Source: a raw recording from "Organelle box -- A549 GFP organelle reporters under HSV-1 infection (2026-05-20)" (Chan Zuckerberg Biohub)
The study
Live human lung adenocarcinoma cells (A549), each well carrying one GFP-tagged organelle marker, were left uninfected or infected with mCherry-tagged herpes simplex virus 1 (HSV-1) at MOI 3 and imaged on a spinning-disk confocal every 3 h.

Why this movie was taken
It is one field of the uninfected control (well D4, 9 fields filmed), for comparison with infected well C4 (14 fields). Fields of one well may overlap and are not independent replicates. Top left: GFP-tagged EEA1, an early endosome marker, as a maximum projection that may not span the whole cell depth. Top right: label-free phase reconstructed from brightfield, one plane. Bottom left: the virus's mCherry channel, one plane; no virus was added here. Bottom right: Hoechst (DNA), one plane. There are 8 frames, at 0 to 21 h after virus was added to the infected wells; cells can move, divide or detach unseen between frames. Scale 0.349 µm per pixel. Contrast is fixed, with gamma 0.7 for fluorescence; the brightest parts can saturate. Bleaching, drift and focus are not corrected. The field was not chosen for what it shows and may be uneventful.

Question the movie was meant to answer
Without virus, what do the EEA1 signal, the cells and their nuclei look like over 21 h, and what, if anything, changes?

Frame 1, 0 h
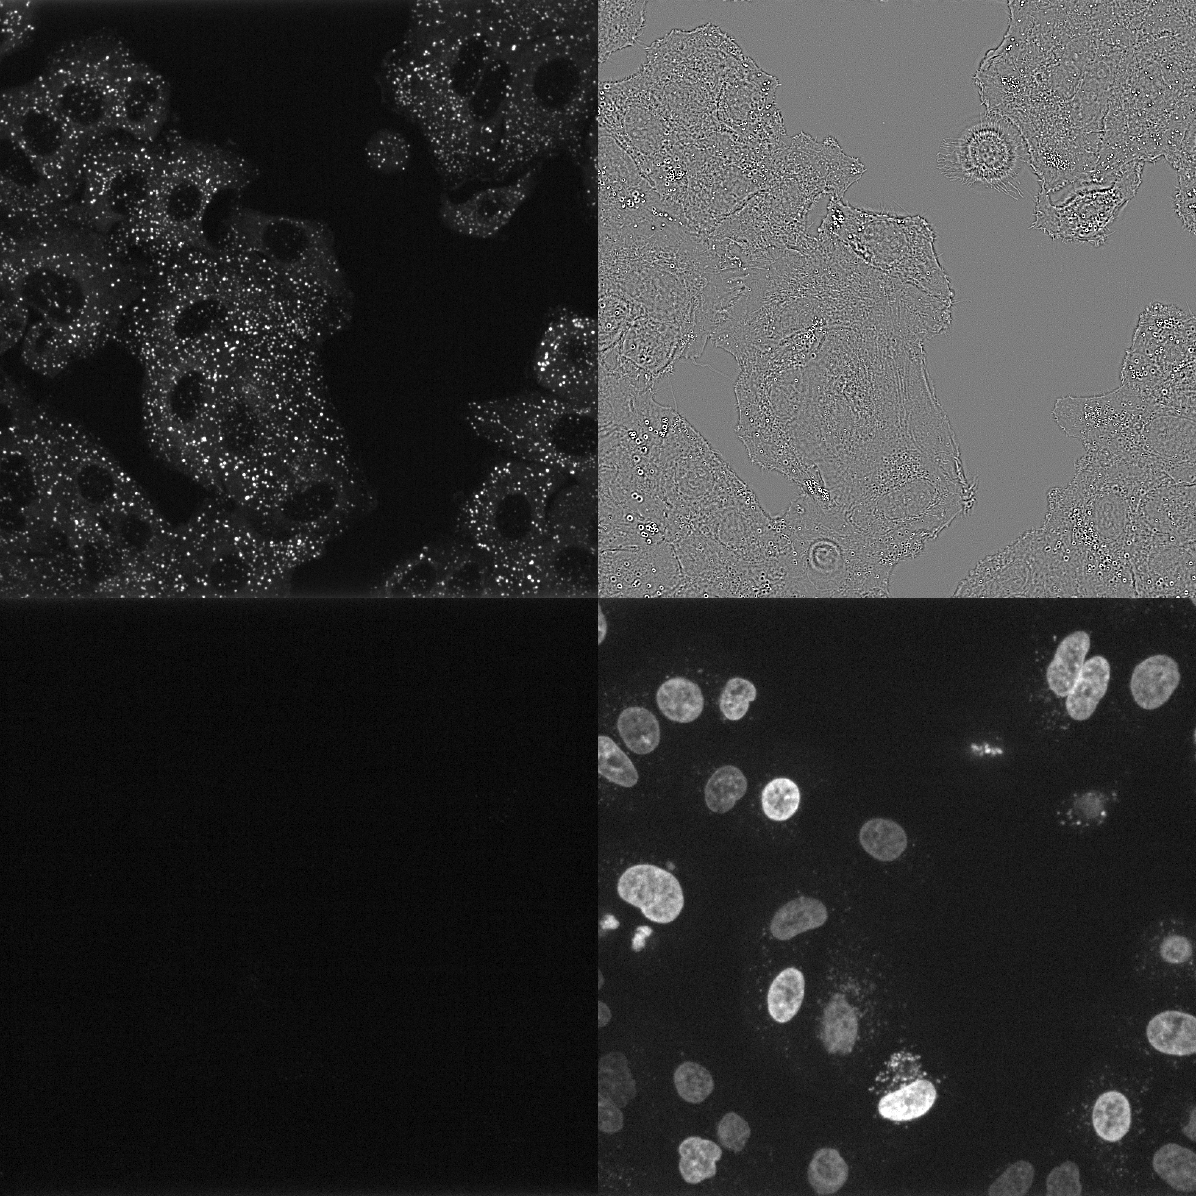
These A549 cells are epithelial-like lung adenocarcinoma cells that grow as adherent islands, here spread thin with free edges facing open substrate, so they have room to migrate and divide. EEA1 is a tether recruited to early endosomes by Rab5-GTP and the lipid PI3P; it captures incoming vesicles and promotes their fusion, before cargo is recycled or sent toward lysosomes. It cycles between membrane and cytosol, which fits the bright GFP puncta over a dim cytoplasmic haze that spares the nuclei. The puncta are scattered throughout most cells rather than gathered in one cluster, and expression differs between cells.

The culture is proliferating. One isolated cell has rounded up, held by radiating retraction fibres, and its chromosomes form a compact bar, a metaphase plate seen edge-on; its endosomes remain separate EEA1 puncta. Two small, condensed DNA masses in the left-hand island may be a daughter pair finishing division. Most other nuclei are smooth and in interphase. A few cells carry Hoechst-positive specks outside the nucleus, possibly dye held in lysosomes or ingested DNA debris.

The mCherry channel is empty, as expected without virus. The field will therefore show how much endosomes, cells and nuclei change over 21 h through growth, movement and repeated imaging alone.

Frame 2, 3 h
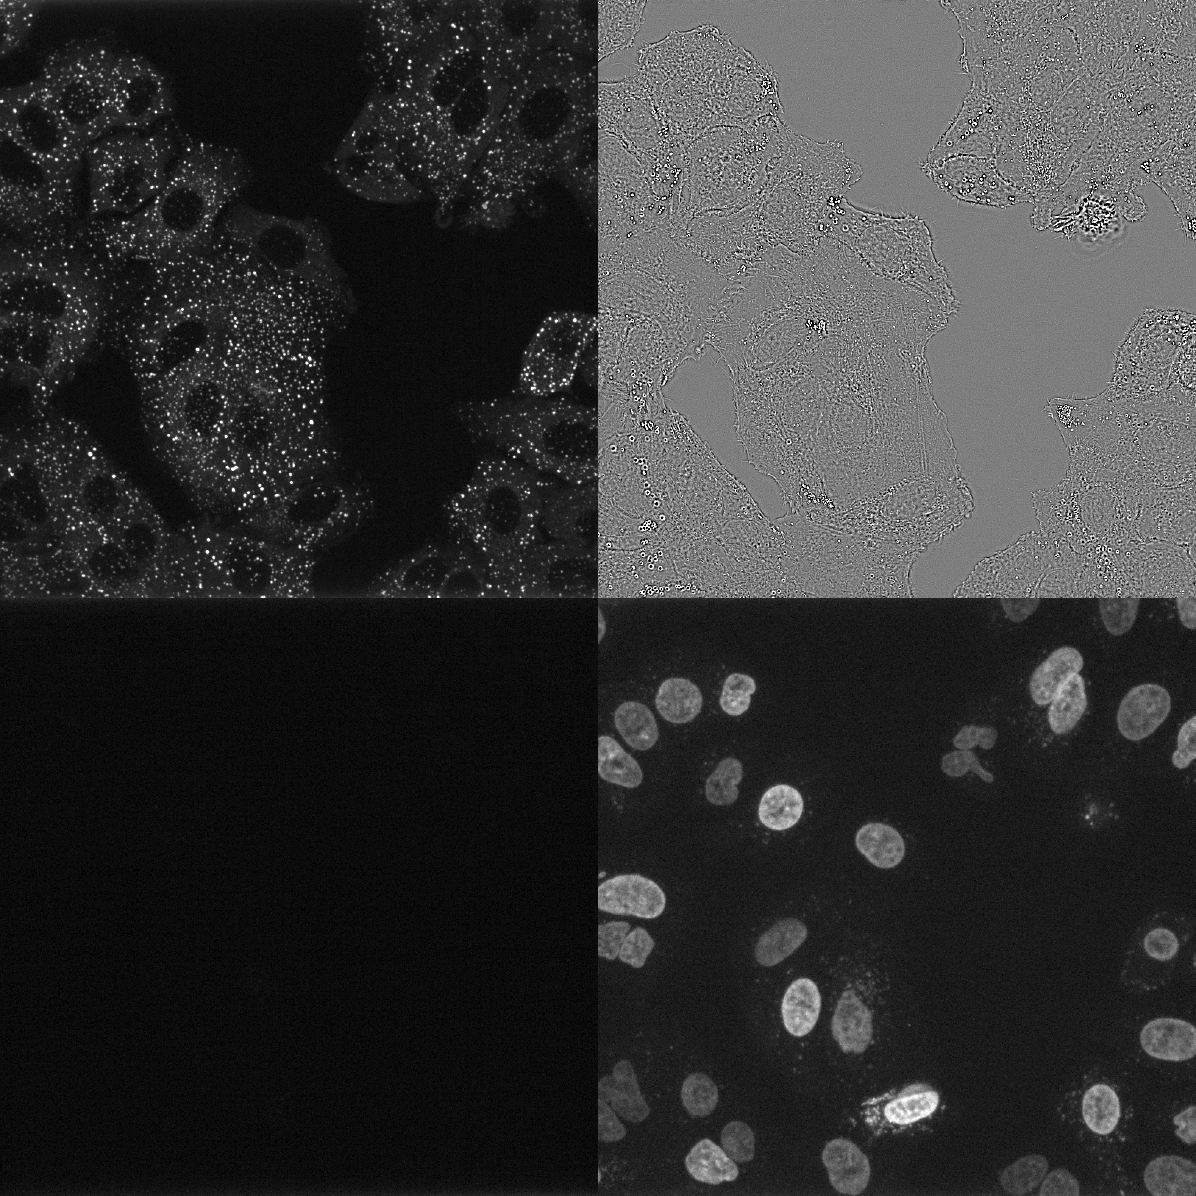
Cell division carries on in this uninfected culture. The isolated metaphase cell has left mitosis: in place of its chromosome bar lie two closely paired, dim nuclei, and the formerly round cell body has given way to flattened cytoplasm joined to the upper-right island. Both nuclei are lobed and one trails a tail. New envelopes often form irregularly, but a lagging chromosome or chromatin bridge could also explain the tail. The condensed pair in the left-hand island has become two softly textured, adjacent nuclei, supporting the earlier reading of a finishing division.

The upper-right island is advancing into the gap, bringing new nuclei into view. At its edge, the small cell with cytoplasmic Hoechst specks has become rough and blebbed, and its nucleus has almost left the focal plane. It is probably dying or detaching, though rounding alone is possible.

Elsewhere EEA1 puncta remain numerous and dispersed, with no obvious clustering, and the re-spread daughters contain them too. The mCherry channel stays empty.

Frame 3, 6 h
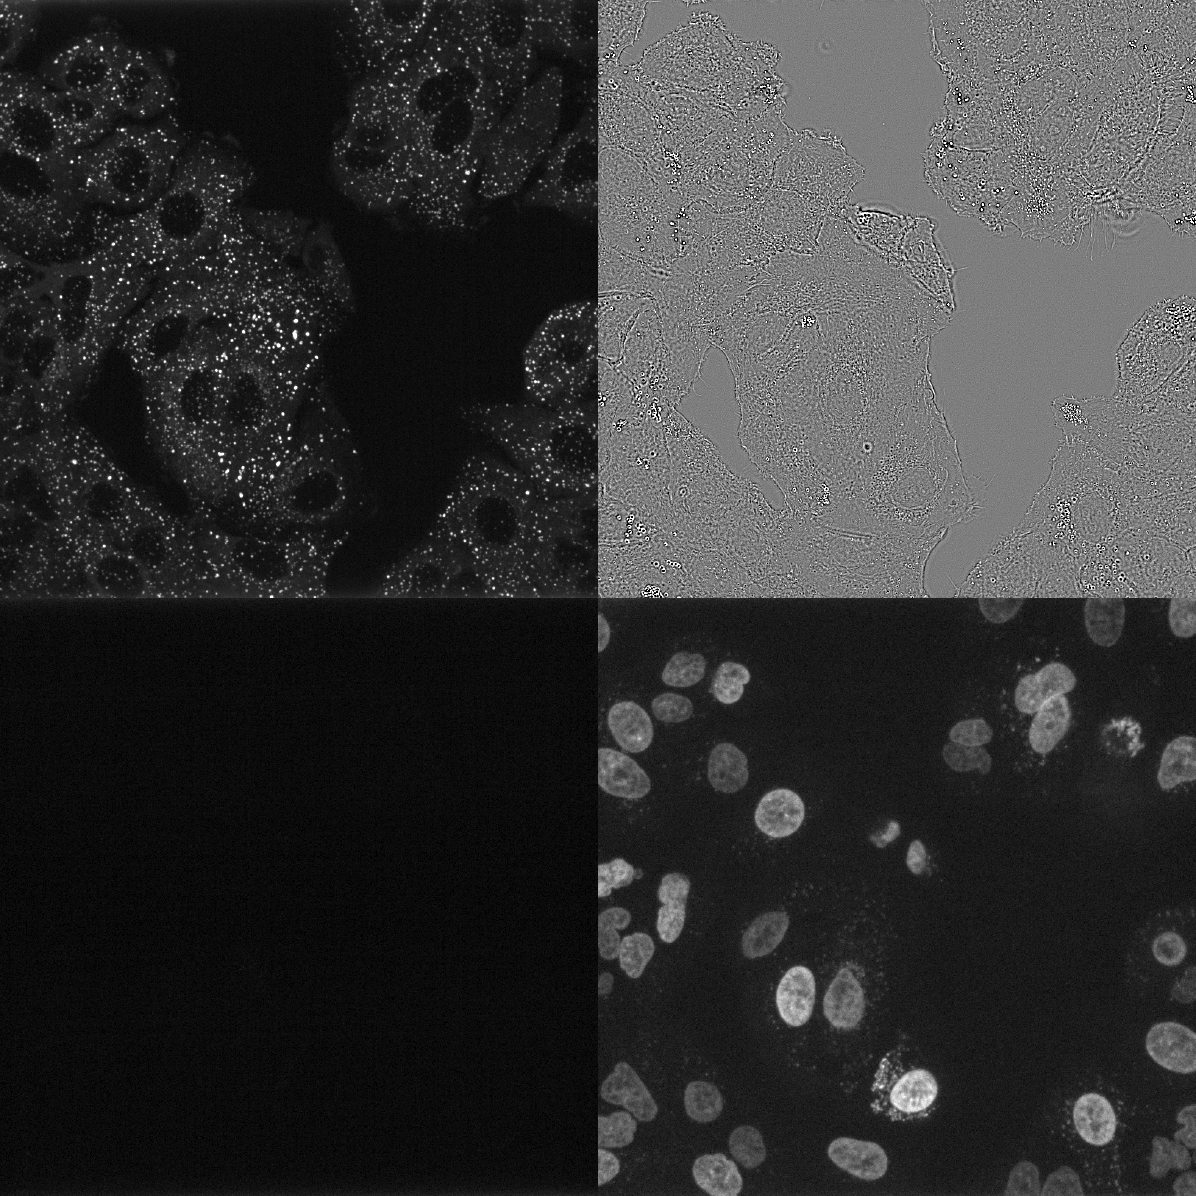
The uninfected cells keep dividing, in several places. In the upper-right island a large smooth nucleus has given way to a ring of Hoechst-bright clumps about 12 µm across, inside a drawn-in cell whose EEA1 signal no longer shows a nuclear void. This is probably prometaphase, with the envelope gone and chromosomes ringed around the forming spindle; the retraction fibres at its outer end fit a cell pulling in. Its EEA1 puncta are few and faint.

At the central island's free edge, two small, compact nuclei inside raised, bright-edged cells have replaced one interphase nucleus, so division has just finished there. Like the mother, they have weak EEA1 signal. In the left-hand island two more nuclei have each been replaced by a smaller pair: a round one in its upper part, and lower down a large, bright one whose presumed daughters are irregular.

The earlier tailed daughter has filled out, but its tail survives as a blunt knob, so remodelling is incomplete or some chromatin remains displaced. The rough, blebbed cell is no longer in focus and may be lifting off.

EEA1 puncta stay dispersed. The brightest lie in the large central cells, a cell-to-cell difference already present at 3 h. The mCherry channel stays empty.

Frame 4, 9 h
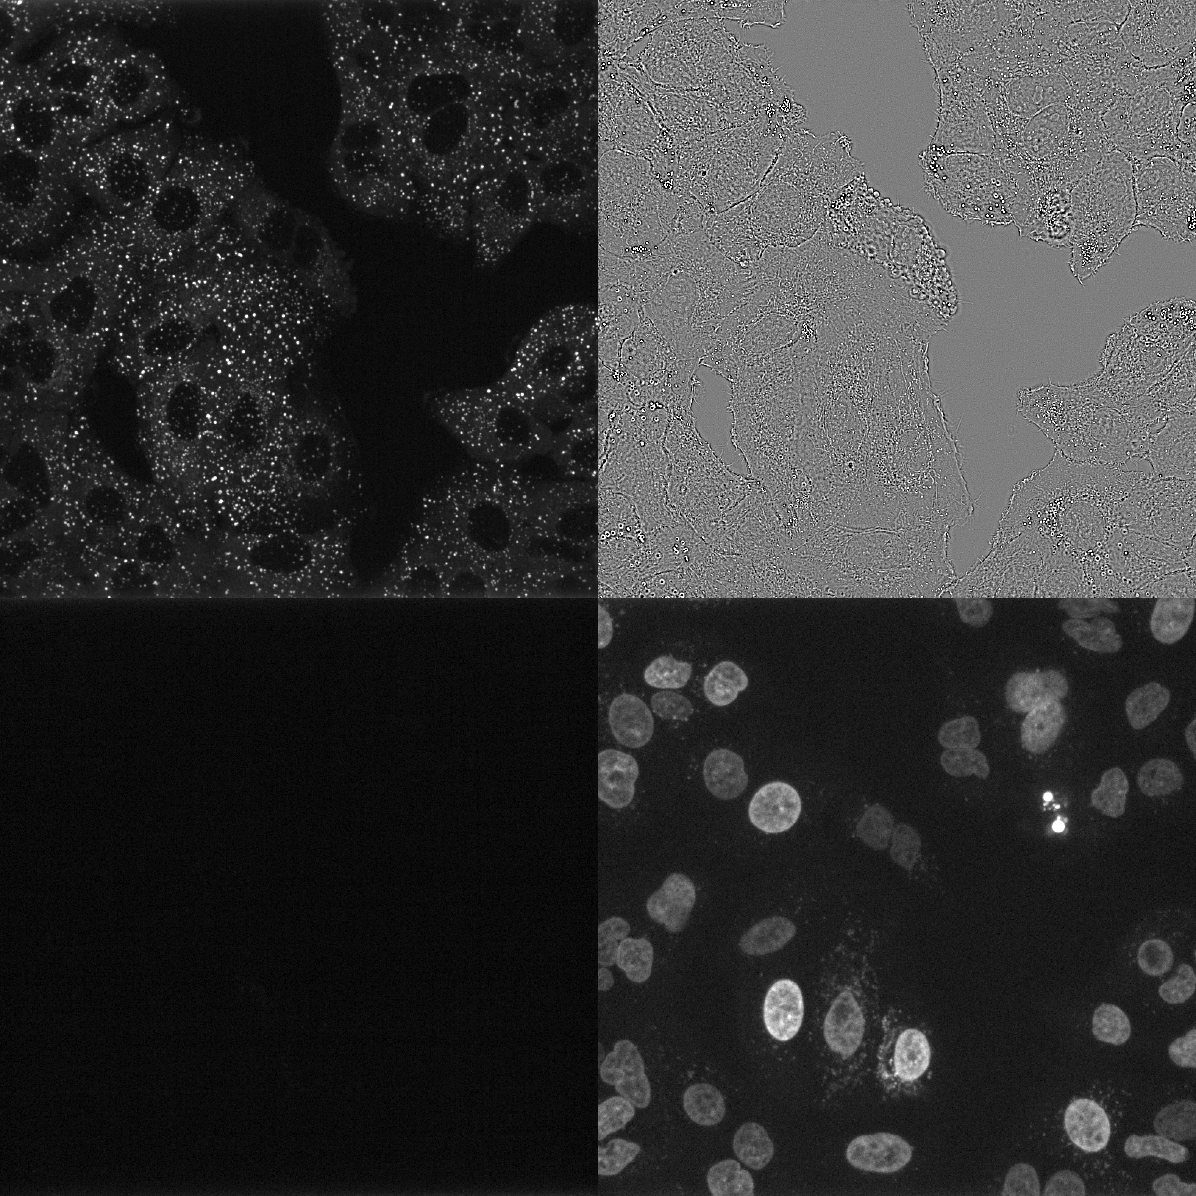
One cell at the lower edge of the upper-right island is now dying, probably by apoptosis: its DNA has collapsed into intensely Hoechst-bright, smooth balls and smaller fragments inside a shrunken, blebbed body. It may be the rough cell last seen at 3 h, but the gap between frames prevents tracing it. Without virus, this is background death.

Beside it, the presumed prometaphase ring has gone and additional smaller interphase nuclei lie there, each with roughly half the earlier nucleus's Hoechst signal or less, fitting a completed division. In the right-hand island two smaller nuclei have likewise replaced one large nucleus, with a new cell border nearby.

The central-edge daughters survive. Their compact nuclei have enlarged and dimmed, as expected when chromatin decondenses. Their cytoplasm, however, is crowded with refractile globules, perhaps vacuoles or surface blebs, so stress is possible; weak EEA1 signal cannot show whether these are endosomal.

Neighbouring cells extend pointed fronts into open substrate, the hole within the left-hand island narrows, and opposing fronts meet at the lower end of the main gap. EEA1 puncta remain dispersed; the brightest in the central cells are only modestly dimmer, which bleaching or focus could explain. The mCherry channel stays empty.

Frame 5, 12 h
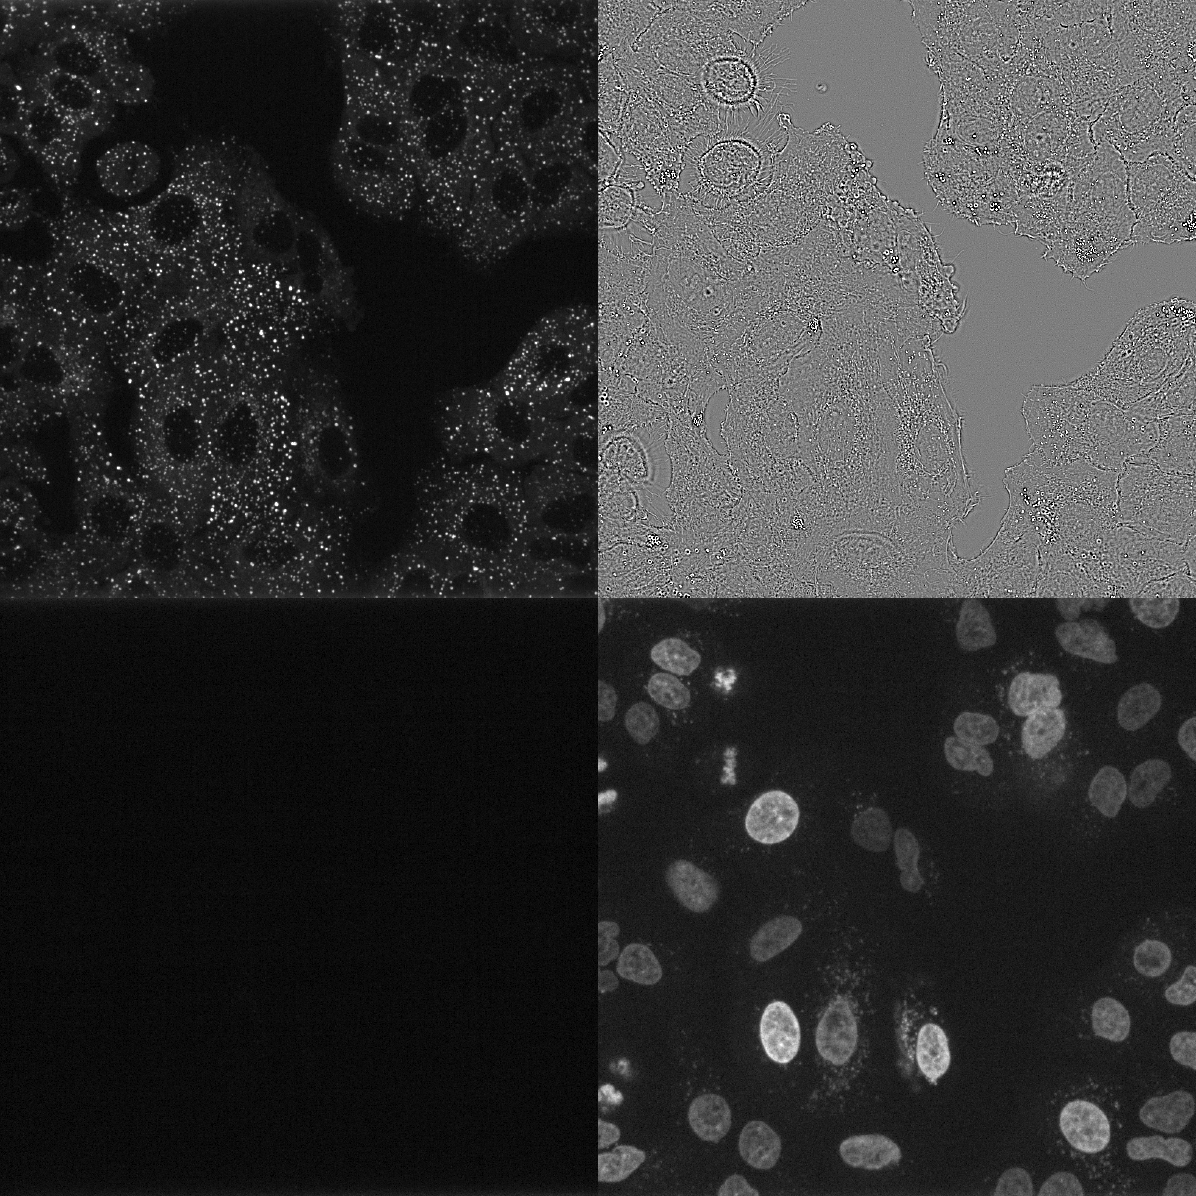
Several cells of the left-hand island have entered mitosis together. In its upper part, two cells have rounded up, both held by radiating retraction fibres. The chromosomes of one form a clumped rosette, suggesting prometaphase or a tilted plate, while its neighbour has an edge-on metaphase plate. At the island's outer margin, paired condensed DNA masses lie in two adjoining rounded cells, suggesting late anaphase or telophase. Further condensed DNA lies lower down in rounded cells, where a strongly lobed nucleus lay at 9 h. Clonal relatedness, chance or slowed mitosis from dye and light could explain the cluster.

EEA1 in the metaphase cell keeps its dispersed puncta, at a density within the interphase range, over a haze about 30% above interphase cytoplasm, perhaps because a round cell is thicker in projection. In other human cells EEA1-bearing endosomes remain in the mitotic cytoplasm but are scarcer on the spindle (PMC6163544); this projection cannot test that.

The dying cell's bright DNA balls have left the focal plane, leaving a granular remnant. The central-edge daughters have flattened and lost most globules, so their earlier blebbed look was transient. Bright EEA1 puncta in the central cells are little changed since 9 h. The mCherry channel stays empty.

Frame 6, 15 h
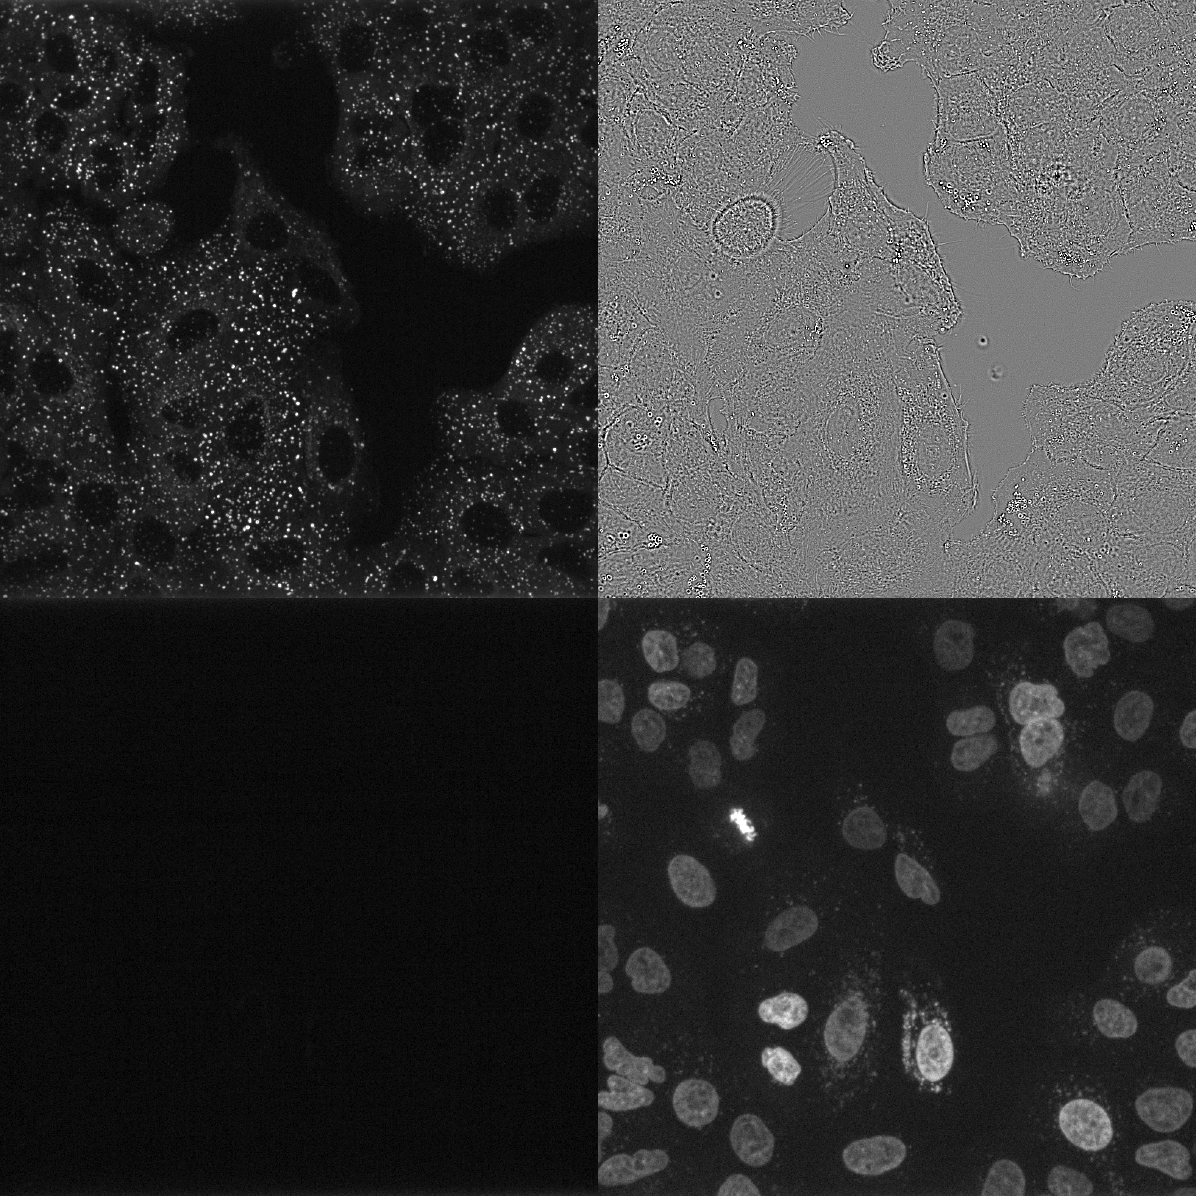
The cluster of mitoses in the left-hand island has resolved. In its upper part, where the rosette and metaphase-plate cells stood, four additional small, dim interphase nuclei lie among flattened cells, matching two completed divisions. Lower at the island's margin, lobed nuclei occupy the place of the condensed DNA; the nucleus there was already lobed before mitosis, so the irregular shape need not have arisen in this division. Exit within 3 h argues against arrest, but sampling every 3 h cannot exclude modest slowing, which strong illumination causes in other human cells (PMC10620154).

Two Hoechst-bright interphase nuclei from 12 h have also moved on. The round one is now an edge-on metaphase plate, while the oval one has given way to two bright, lumpy daughter nuclei. Replicated DNA before mitosis could explain their brightness, but dye uptake also varies, and other bright nuclei have not divided.

The new metaphase cell has drawn in, leaving retraction fibres across substrate it probably vacated. It again shows EEA1 puncta over a raised haze. Elsewhere puncta stay dispersed; one cell beside the closing hole contains a faint EEA1 ring almost 3 µm wide, possibly an enlarged endosome. Upper cells spread and narrow the gap; mCherry stays empty.

